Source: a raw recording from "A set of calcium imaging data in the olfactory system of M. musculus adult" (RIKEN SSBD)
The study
In vivo two-photon GCaMP imaging of the adult mouse olfactory system (sensory neurons, their axon terminals in bulb glomeruli, and mitral/tufted cells), comparing activity during nasal airflow (natural breathing, artificial sniffing or continuous flow) and during odors.

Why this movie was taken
One of several running-wheel recordings, in a collection where narrow strips are scanned fast to follow single sniff cycles. It shows the olfactory bulb of a living Thy1-GCaMP6f mouse; the signal is inferred to come from mitral/tufted cell dendrites in glomeruli. Awake natural breathing is inferred from the file name, although the archive title says artificial sniffing. No odor is listed and sniff times are unknown. Both panels show the same 477 x 24 µm strip (about 0.66 µm per displayed pixel, enlarged 3x). Top: fluorescence in gray, fixed contrast, lightly smoothed. Bottom: dF/F against the whole-movie mean, blurred 5 µm: black no change, red +30%, yellow +80%, white +150% or more, blue -25%, cyan -50%. 431 frames, 0.035 s apart, cover 60.0 to 74.9 s of a 480 s recording. Detector offset is not subtracted, and motion and bleaching are uncorrected, so movement may mimic signal. The excerpt was not chosen for its content and may be uneventful.

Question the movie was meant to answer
Does calcium signal in the strip change over time without a listed odor, and if so, where, how fast and with what pattern?

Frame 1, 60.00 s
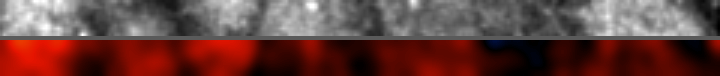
The mouse's olfactory bulb is caught with calcium already above average in some glomeruli, as would be expected if their mitral and tufted cells had just been driven, perhaps by a breath. These output neurons each send an apical dendrite into a single glomerulus, where its tuft receives glutamate from sensory axons that share one odorant receptor. Juxtaglomerular interneurons restrain both the axon terminals and the tufts. Depolarization and spiking let calcium into the dendrites. In the cortex of one Thy1-GCaMP6f line the signal halves in about 0.14 s (PMC4177405), so fast breaths should overlap but not vanish. In other work, airflow alone drives sniff-locked activity, partly because sensory neurons are mechanosensitive (PMC7378796); room or body odors could do the same. This recording asks whether such activity appears, and whether glomeruli share its timing.

The mottled bright territories, separated by dimmer gaps, are probably glomeruli packed with labelled dendrites. The glomerulus at one end averages about 25% above its movie mean and another nearby about 20%, while the middle territories are only slightly raised and one dim gap sits just below its mean. This unevenness suggests glomerulus-specific drive, but brain movement could add to it, and one frame cannot show whether calcium is rising or falling.

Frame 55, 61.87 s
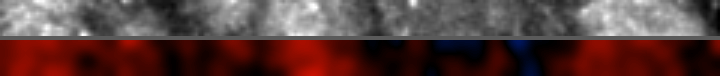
The glomeruli are driven together and then lose calcium together, but each answers with its own size and timing. The first glomerulus fades from its early high by 60.31 s as the one at the far end brightens, peaking about 30% above its mean near 60.45 s. Between 60.66 and 60.73 s the broad middle territory then leaps from near its mean to about 40% above and holds there until 60.87 s, while the far-end glomerulus climbs again to about 35%. The middle territory's neighbour stays near its mean, so the rise stops at the dim gap between them. That border suggests separate receptor input or local inhibition.

The neighbour dips first, by 60.94 s, and by 61.18 s all the main glomeruli are about 20% below their means. The middle territory takes about 0.2 s to fall from its peak to its mean, as GCaMP6f should when drive stops. The first-end glomeruli and the neighbour return to about their means by 61.28 s, leaving the middle territory low, and by 61.87 s both ends and the neighbour are modestly raised. Bright structures shift sideways by less than 1 µm, so sideways motion is a poor explanation; a pause between breaths, perhaps deepened by inhibition, is a guess.

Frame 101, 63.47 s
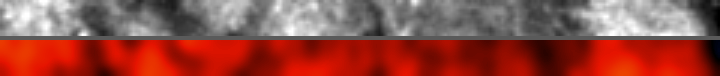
Calcium now rises in nearly all the glomeruli within a tenth of a second of each other, so their mitral and tufted cells probably received a shared burst of drive. Until 62.95 s activity was weak and patchy: the first glomerulus sank to about its mean, and at 62.81 s the broad middle territory was 10–15% above its mean while its neighbour fell just below. The neighbour and the far-end glomerulus make a separate small pulse at 63.19–63.22 s, about 15–20% above their means, which runs down by 63.40 s. The first glomerulus meanwhile starts the larger burst, already about 25% above its mean at 63.40 s. By 63.47 s it and the one beside it stand near 30%, the far-end glomerulus has jumped from near its mean to almost the same level, and the middle territory reaches only 15–20%.

That speed suits GCaMP6f following a dendritic burst. A strong inhalation that excites many receptor types is a plausible cause, with unequal gain reflecting receptor input and local inhibition; arousal-related input is another. The bright fine structures keep their places, which argues against sideways motion, but a shift in depth could still contribute.

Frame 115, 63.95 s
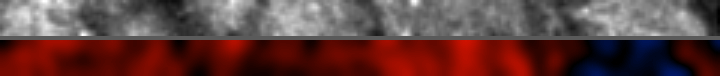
The shared burst breaks into glomerulus-specific time courses, as if a second pulse of drive reached most of the strip while the far-end glomerulus was running down. That glomerulus peaks about a third above its mean at 63.50–63.53 s, as most of the others ease, and holds about 25% until 63.74 s. The broad middle territory, weakest in the first burst, leaps from about 15–20% to nearly 40% between 63.64 and 63.71 s. Its neighbour and the glomeruli near the first end peak one frame later, at about 30–35%, so they take part too. By 63.88 s calcium is falling throughout; at 63.95 s the far-end glomerulus is about at its mean while the middle territory is still nearly 20% above.

Two rises roughly a quarter of a second apart would fit successive breaths in an awake mouse, but one interval proves no rhythm. Different receptor inputs, or juxtaglomerular inhibition outlasting the first pulse at the far end, could explain the changed ranking. The far-end drop of about 25 points within 0.17 s is compatible with the roughly 0.14 s half-decay reported for a Thy1-GCaMP6f line (PMC4177405), so movement need not be invoked.

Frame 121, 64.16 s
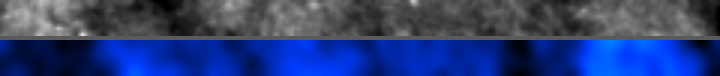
The mitral and tufted cells are probably no longer being driven, so calcium drains from their dendrites across the strip in a shared lull. The far-end glomerulus, first below its mean, keeps falling from slightly below to about 25–30% below. The glomeruli toward the first end cross their means around 64.02 s and the broad middle territory by 64.05 s, preserving the order in which they ran down after the second pulse. The middle territory goes from about 20% above to 15% below its mean, and the decline slows after 64.09 s, as expected when calcium nears a floor.

Because each mean includes active periods, a negative value need not mean active suppression. The far-end glomerulus's deep trough may reflect more activity over the movie, though juxtaglomerular inhibition could contribute. The first glomerulus stays only about 5–10% below its mean, and a thin process beside the middle territory falls last, perhaps a dendrite with its own timing. Fine structures hold their places, so sideways motion is unlikely; a pause between breaths remains a guess.

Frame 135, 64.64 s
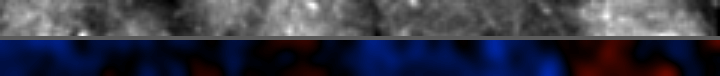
The lull breaks first in one glomerulus and then across most of the strip, as if a weak pulse of drive reached mainly the far-end tufts before a broader one followed. The far-end glomerulus sinks a little further by 64.23 s, then climbs to just below its mean by 64.33 s while the middle territories stay low, and runs down again to about 25% below by 64.57 s. The first glomerulus holds near its mean until 64.33 s, then drops to a similar depth, so its earlier shallow level was not its floor.

By 64.64 s calcium has risen almost everywhere, with the far-end glomerulus and the middle territory's neighbour at about their means and the middle territory still slightly below. The two upstrokes, about 0.3 s apart, could follow breaths of unequal strength, with the far-end receptor input the most sensitive. The last rise, 15–30 points within 0.07 s, is fast but spans glomeruli unequally and comes with less than 1 µm of sideways movement, so calcium is the likelier main cause; a depth shift may contribute. The thin process stays within about 10% of its mean throughout.

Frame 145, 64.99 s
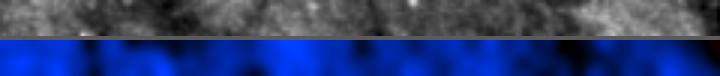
The weak pulse runs down from the first end toward the far end, so the mitral and tufted cells probably lose their shared drive but leave calcium at different times. The glomeruli toward the first end and the middle territory's neighbour, near their means at 64.64 s, slip gradually until 64.82 s and are about 15–20% below by 64.99 s. The far-end glomerulus peaks about 15% above its mean at 64.71 s and stays slightly raised until 64.92 s, falling below it only afterwards. It also ran down late after the first shared burst, so stronger or longer receptor input, or weaker local inhibition, may prolong its response.

Tissue pulsing is visible at the same time: a bright streak in the far-end glomerulus strengthens at 64.71, 64.82 and 64.92 s, just when a bright spot in the neighbour fades, roughly ten times a second, possibly with the heartbeat. At that rate it moves the tissue by only a fraction of a micrometre sideways and changes whole-glomerulus signals by about 1 point, so it does not account for rises and falls of 20–30 points.

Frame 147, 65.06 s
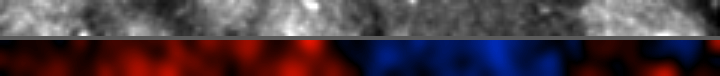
A new pulse of drive probably reaches the mitral and tufted cells of the glomeruli from the first end through the middle territory's neighbour, while the broad middle territory is largely left out. Calcium on that side climbs from about 15–20% below its mean to just below it by 65.02 s, then to 5–12% above by 65.06 s. The middle territory stays about 10% below, and the rise stops near the dim gap separating it from its neighbour. Such a border suggests glomerulus-specific input or inhibition; the middle territory also lagged in the first shared burst. The far-end glomerulus returns only patchily to its mean.

Tissue pulsing continues: the neighbour's bright spot fades at 65.02 s but is present at both 64.99 and 65.06 s, so the pulsing does not explain the difference between them. A gain of 25–30 points within 0.07 s is fast for GCaMP6f, and a depth shift may add to it, but movement of the whole tissue would not spare the middle territory.

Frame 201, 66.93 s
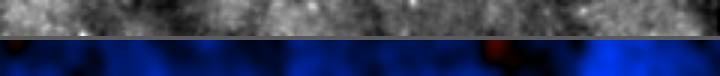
The mitral and tufted cells toward the first end probably receive rapid repeated drive. Their glomeruli are mostly 5–20% above their means from 65.2 to 66.8 s, longer than one brief GCaMP6f transient should last, with the first glomerulus easing to its mean after 66.3 s. Small pulses ride on this level: from 65.82 to 66.76 s the strip peaks every 0.14–0.17 s, about 6 per second. Such a rate fits fast sniffing, and rapid sniffing of clean air raises calcium across the bulb in awake mice (PMC3610170), but no sniffs were recorded here.

The broad middle territory responds in larger, separate steps: about 25% above its mean at 65.20–65.30 s, 20% at 65.51 s, 16% below at 65.89 s while the first glomerulus is raised, then about 30% above at 66.03 s and back by 66.27 s. Both larger rises stop partway across, leaving the side toward the far end near its mean, so this territory probably holds at least two glomeruli with separate input. Such a border, with neighbouring bright spots in place, is hard to explain by movement.

The far-end glomerulus hovers near its mean after 65.6 s. By 66.93 s nearly the whole strip is below average and this glomerulus is lowest, about 20%, consistent with a shared loss of drive.

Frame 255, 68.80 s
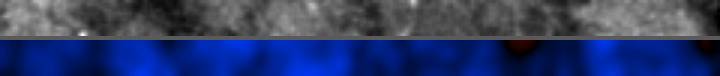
The mitral and tufted cells probably pass through one strip-wide cycle of excitation between two lulls, and inside it glomeruli take turns. Nearly all remain below their means at 67.24 s, return to a patchwork around them by 67.55 s, and stand about 15–20% above them at 67.87 s. The broad middle territory then rises on its own to about 26% at 68.07–68.11 s while the far-end glomerulus slips to its mean. As the middle territory drains, the far-end glomerulus rises alone to about 25% at 68.25 s. The alternation within 0.15 s argues for separate receptor inputs or local inhibition, because movement should not raise one and then the other in turn.

By 68.52 s calcium has dropped to roughly 10–20% below the mean, a fall compatible with GCaMP6f decay once drive stops. The lull is not empty: a small pulse brings most glomeruli, except the middle territory, back to about their means at 68.63–68.66 s before they sink again by 68.80 s. Breaths, merged during the cycle and separate in the lull, could explain this, as could arousal-related input. A patch near the thin process stays close to its mean through both lulls, suggesting separate timing or local movement.

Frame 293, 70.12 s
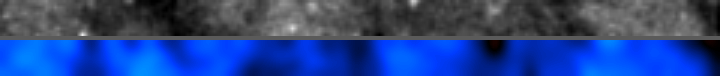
The mitral and tufted cells are probably driven weakly but repeatedly, so the lull deepens while small pulses continue inside it. Pulses peak at 68.94, 69.22, 69.53 and 69.91 s, about 0.3–0.4 s apart and following one at 68.63 s. This is close to three per second. The resting breathing of an awake mouse could pace them, since respiration spans 2–12 per second depending on behaviour (PMC7378796); sniffs were not recorded. One pause between breaths would not explain a lull that contains several pulses.

The glomeruli answer unequally. The far-end glomerulus returns to its mean or slightly above at 68.94 and 69.22 s, then weakens. The middle territory's neighbour swings between about 8–10% below its mean at each later peak and 20% or more below between them. The middle territory hardly responds and stays about 20–25% below. The first glomerulus drops from near its mean at 68.94 s to over 20% below by 69.18 s and about 35% below by 69.77 s, the deepest.

Fine structures near the thin process come into view from 69.67 s, so a small depth shift may contribute, but unequal swings in neighbouring glomeruli are hard to attribute to it.

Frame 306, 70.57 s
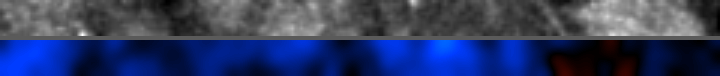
Two more pulses of drive probably reach the mitral and tufted cells, about a third of a second apart, and a different glomerulus answers each most strongly. The one at 70.22–70.26 s is largest in the first glomerulus, which climbs from about 30% below its mean to about 12% below, while the far-end glomerulus recovers by only a few points. After a trough at 70.43 s, with the far end and the middle territory's neighbour 25–30% below, the pulse at 70.57 s is largest at the far end, which rises from about 24% below to near its mean within 0.07 s. The neighbour and the glomeruli between it and the first end rise too, by about 10–15 points to roughly 10% below; the middle territory and first glomerulus barely move.

The pulse is therefore shared but unequal, as if receptor inputs differ in sensitivity from breath to breath; local inhibition could also reset their ranking. The spacing continues that of the preceding pulses.

The final rise is fast for GCaMP6f. A diagonal process beside the far end sharpens with it, suggesting a depth shift, but was also clear at 70.43 s when that glomerulus was lowest, so depth alone is a poor explanation.

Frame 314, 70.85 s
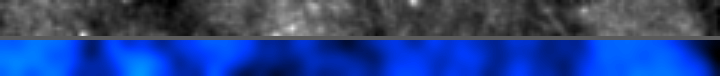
The shared pulse ends and calcium drains again from the mitral and tufted dendrites of most glomeruli. The far-end tufts, which answered it most, hold calcium near their mean until 70.64 s, then lose it steadily: about 15% below by 70.74 s and nearly 30% below by 70.85 s. A quarter-second decline suits GCaMP6f after drive stops, and its steadiness, with the diagonal process still visible, makes calcium a better explanation than tissue pulsing. The glomeruli between the first end and the middle territory's neighbour peaked with it at about 10% below their means and fall in step to about 25% below.

The first glomerulus barely took part; it sinks from about 20% to 30% below, so the lull deepens there too. The middle territory rises by only a few points at 70.60 s and returns to about 20–25% below, while its neighbour stays about 15% below. Both ends drop together between 70.74 and 70.81 s as fine bright spots sharpen in that neighbour, so a small depth shift may exaggerate this contrast. Shared loss of drive remains the likelier cause of the overall fall.

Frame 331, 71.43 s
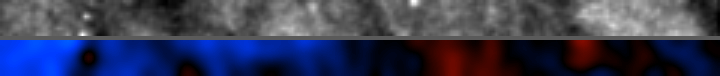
The mitral and tufted cells probably receive two more pulses of drive, and the second is strong enough to lift part of the strip out of the lull. The first, at 70.95–71.02 s, is weak and strip-wide: the far-end glomerulus recovers from nearly 30% to about 12–15% below its mean, and all sink again by 71.16 s. The second peaks about 0.3 s later. The far-end glomerulus goes from about 20% below at 71.16 s to 17% above at 71.26 s; the middle territory follows, reaching 11–14% above at 71.33–71.37 s.

The middle territory's neighbour and the glomeruli toward the first end join the pulse from a deeper floor, rising 15–20 points but staying 10–15% below their means. Only the first glomerulus is nearly left out. The step at the dim gap is thus a difference in level, perhaps from different input or inhibition, more than in participation. A stronger inhalation could explain the recruitment, and the spacing still fits about three breaths per second.

By 71.43 s the far end has fallen to its mean while part of the middle territory stays slightly raised. The diagonal process fades during the rise, so a depth shift may contribute, but hardly explains the staggered onset.

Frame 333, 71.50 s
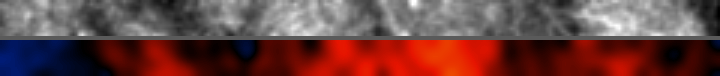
The mitral and tufted cells of the whole strip now probably receive a new pulse of shared drive, which ends the long lull. The broad middle territory leads, climbing from about 4% above its mean to 19% at 71.47 s and about 32% at 71.50 s. Its neighbour rises from about 10% below to 16% above, and the rise now crosses the dim gap between them. That border therefore probably marks separate inputs with different thresholds, not a fixed barrier. The far-end glomerulus regains only about 11%, while the first glomerulus rises from about 24% below to 7% below its mean.

This pulse comes about 0.2 s after the previous one, sooner than the third of a second that separated pulses in the lull, so it adds to calcium that has not yet drained. Faster or stronger inhalation could do this, as could arousal-related input. Gains of 17–28 points within 0.07 s over most of the strip are fast for GCaMP6f. A bright spot near the first end vanishes and the diagonal process reappears, so movement may add to the rise, although sideways shifts stay below 1 µm.

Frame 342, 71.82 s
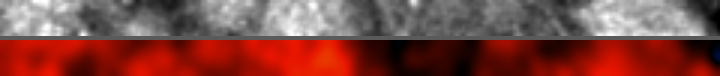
Two further pulses follow about 0.17 s apart, and the balance shifts toward the first end as the broad middle territory stops being driven. At 71.64–71.71 s calcium jumps almost everywhere: the glomeruli between the first end and the middle territory's neighbour, which had slipped back to 5–15% above their means, reach about 20–35%, the neighbour climbs from about its mean to 33%, and the middle territory holds near 30%. The middle territory then drains to its mean by 71.82 s, while the neighbour stays 25–30% above. The first glomerulus joins last, climbing from about 10% below at 71.57 s to 23% above at 71.82 s, so its earlier silence was a delay. The far-end glomerulus stays modestly raised.

Different receptor-input latencies, or inhibition by juxtaglomerular cells, could produce this sequence. Pulses this close could be fast sniffs, which overlap in GCaMP6f and hold calcium up. The dim gap is again a sharp border, its active side reversed from 71.33 s. The jump of about 20 points in one frame is steep and may include movement, but the opposite, sustained trends across the gap favour separate activity.

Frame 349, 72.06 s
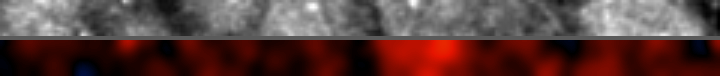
The mitral and tufted cells of one glomerulus, the part of the middle territory nearer the first end, probably receive fresh drive as the others lose theirs. Its calcium slips from just above its mean to slightly below at 71.92 s, recovers by 71.99 s, then reaches about 20% above by 72.06 s. Meanwhile its neighbour and the first-end glomeruli decline from 20–30% above their means to within about 10%, and the far-end glomerulus follows after a brief peak near 27% at 71.85 s.

The rise stops at the dim gap and fades again partway across the middle territory, where calcium is about 8% above its mean, much as at 65.99 s. This strengthens the case for two glomeruli there. Later receptor input, or release from juxtaglomerular inhibition, could explain the opposite timing. A rise of about 25 points in 0.14 s is feasible for GCaMP6f. The diagonal process fades at 71.99 s, so some movement occurs, but the bright spots stay in place and so local a change is hard to attribute to it.

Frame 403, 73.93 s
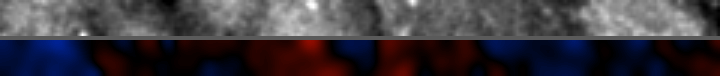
The mitral and tufted cells probably go through another cycle of shared drive between two lulls, with individual glomeruli still keeping their own timing. By 72.20 s calcium is 10–18% below its mean in much of the strip, but the first glomerulus stays about 10% above. From 72.47 to 73.31 s most glomeruli are raised, about 10–20% at 72.68 s, with the first glomerulus reaching 27% at 72.75 s. Small pulses recur every 0.1–0.2 s on this level, roughly six per second, as fast sniffing with overlapping GCaMP6f signals could produce.

At 73.31 s the part of the middle territory nearer the first end reaches about 30%, while the tissue beyond it and the far-end glomerulus are near their means and the glomeruli on its other side are 10–20% above. The rise ends at the same internal border as earlier ones, with bright spots in place, so a separate glomerulus with its own receptor input is now the better reading. It also stays near its mean when most others drop to 10–20% below at 73.65 s.

At 73.93 s recovery is patchy: the middle territory's neighbour is slightly raised, but the first glomerulus is about 8% below. A fine process appearing at 72.99 s indicates some depth shift.

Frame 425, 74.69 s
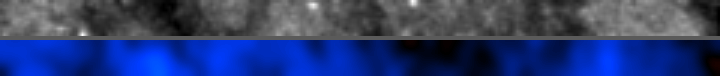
The mitral and tufted cells probably pass through one more cycle of shared drive, answered most strongly in the part of the middle territory nearer the first end. From at or just below the mean across the strip at 74.07 s, the far-end glomerulus rises slightly first. By 74.31 s that part of the middle territory is about 34% above its mean, its neighbour about 20% and the first glomerulus 13%, while the far-end glomerulus reaches only 5–10%. A second, smaller pulse follows at 74.41 s. The rise crosses the dim gap but again stops at the middle territory's internal border, strengthening the two-glomerulus reading.

That glomerulus then loses calcium steadily, to about 15% above at 74.52 s and just below its mean by 74.69 s, as GCaMP6f should after brief drive. Most others are 15–22% below by 74.69 s, so they share its onset but not its gain or duration, perhaps through stronger receptor input or weaker local inhibition. A bright spot in the neighbour fades at the peak, so depth shift may contribute. Breathing remains plausible but unproven.

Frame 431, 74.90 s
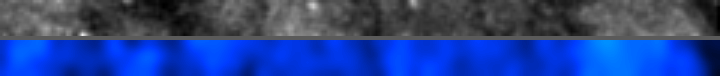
The mitral and tufted cells probably lose the last of their shared drive, so the strip ends in one of its deeper lulls. The part of the middle territory nearer the first end, last to run down, goes from just below its mean to about 25% below by 74.87 s. This completes a decline of over half a second from its peak, as GCaMP6f should show after drive stops. The far-end glomerulus sinks from about 15% to 30% below, again among the deepest. The first glomerulus reaches a similar depth at 74.83 s, then eases slightly, too little to call a new pulse.

Bright spots stay in place and the fall is gradual, which favours calcium over movement. Dim gaps fall less, but unsubtracted detector offset would also shrink their change.

Over the excerpt, activity without a listed odor alternates between shared bursts and lulls, with glomerulus-specific timing and gain. Pulses recurred about three times a second through the long lull and about six times a second in several raised periods, which suits slow breathing alternating with fast sniffing. In other awake mice, bursts of sniffing clean air raise bulb output through overlapping responses (PMC3610170). Without sniff times the link to breathing is not shown.

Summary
Mitral and tufted cells send dendritic tufts into glomeruli, where sensory axons sharing one odorant receptor excite them and juxtaglomerular cells restrain them. GCaMP6f reports the resulting dendritic calcium, with a half-decay near 0.14 s in one Thy1 line (PMC4177405). Several glomeruli were raised at 60.00 s; the middle territory and the far-end glomerulus peaked at 60.7–60.9 s, and the strip collapsed by 61.18 s. After weaker, staggered activity, a shared burst at 63.47 s and a second at 63.71–63.74 s ran down into a lull by 64.16 s. Unequal pulses followed (64.33–65.06 s), then sustained activity toward the first end (65.2–66.8 s) and a shared cycle near 67.87 s, in which the middle territory and the far end then rose in turn. From 68.5 to 71.2 s most of the strip stayed low, but small pulses continued about three times a second. Stronger, closer pulses ended the lull between 71.23 and 71.82 s, and further cycles led to a final lull at 74.90 s. Breath-driven sensory input is the best candidate; visible tissue pulsing near ten times a second changed glomerular signals by only about 1 point.

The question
Yes for change, place, speed and pattern; the cause remains open. Calcium signal changes without a listed odor. Most of the strip was raised at 60.83, 63.47, 63.74, 67.87, 71.68 and 72.75 s and low at 61.18, 64.23, 69.77 and 74.87 s. Glomerular averages ranged from about 35% below to 44% above the mean. Rises took roughly 0.05–0.3 s, falls a few tenths of a second, and the longest lull about 2.7 s. Shared bursts were overlaid by glomerulus-specific timing and gain, as at 68.1–68.25 s and 72.06 s. The rhythm was not fixed but tended to follow the level: nine pulses from 68.63 to 71.30 s were 0.33 s apart on average, while some raised periods carried pulses 0.14–0.2 s apart. These rates suit slow breathing and fast sniffing, but sniffs were not recorded. Sideways movement stayed below 1 µm; shifts in depth, including breathing movement of the brain, cannot be excluded.

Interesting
1. The part of the middle territory nearer the first end rose strongly or separately at 60.76, 65.27, 66.03, 68.07, 72.06, 73.31 and 74.31 s, most often stopping at about the same internal border. It spans about 80 µm, close to the median glomerular diameter of 78 µm (PMC12686850), so it is probably one glomerulus and the tissue beyond it another. Confidence is moderate to high; odor mapping and anatomical outlines would test it.

2. The far-end glomerulus sometimes responded most (64.33, 70.57 s) or first (71.23 s) while others rose less from a deeper floor. Its receptor input may have a lower threshold for weak airflow, or its inhibition may be weaker. Confidence is low to moderate, because depth shifts could contribute; graded artificial sniffs, motion correction and blocking local inhibition would separate these.

3. Calcium tended to be low when pulses were about three per second and high when they were faster. Overlapping responses during sniff bursts explain such rises in other awake mice (PMC3610170), so breathing rate may set the bulb's background activity here. Confidence is high in the pulses, moderate in the link between rate and level, and low to moderate in breathing as the cause; recording sniffing, pupil and wheel movement alongside a calcium-insensitive fluorophore would test it.

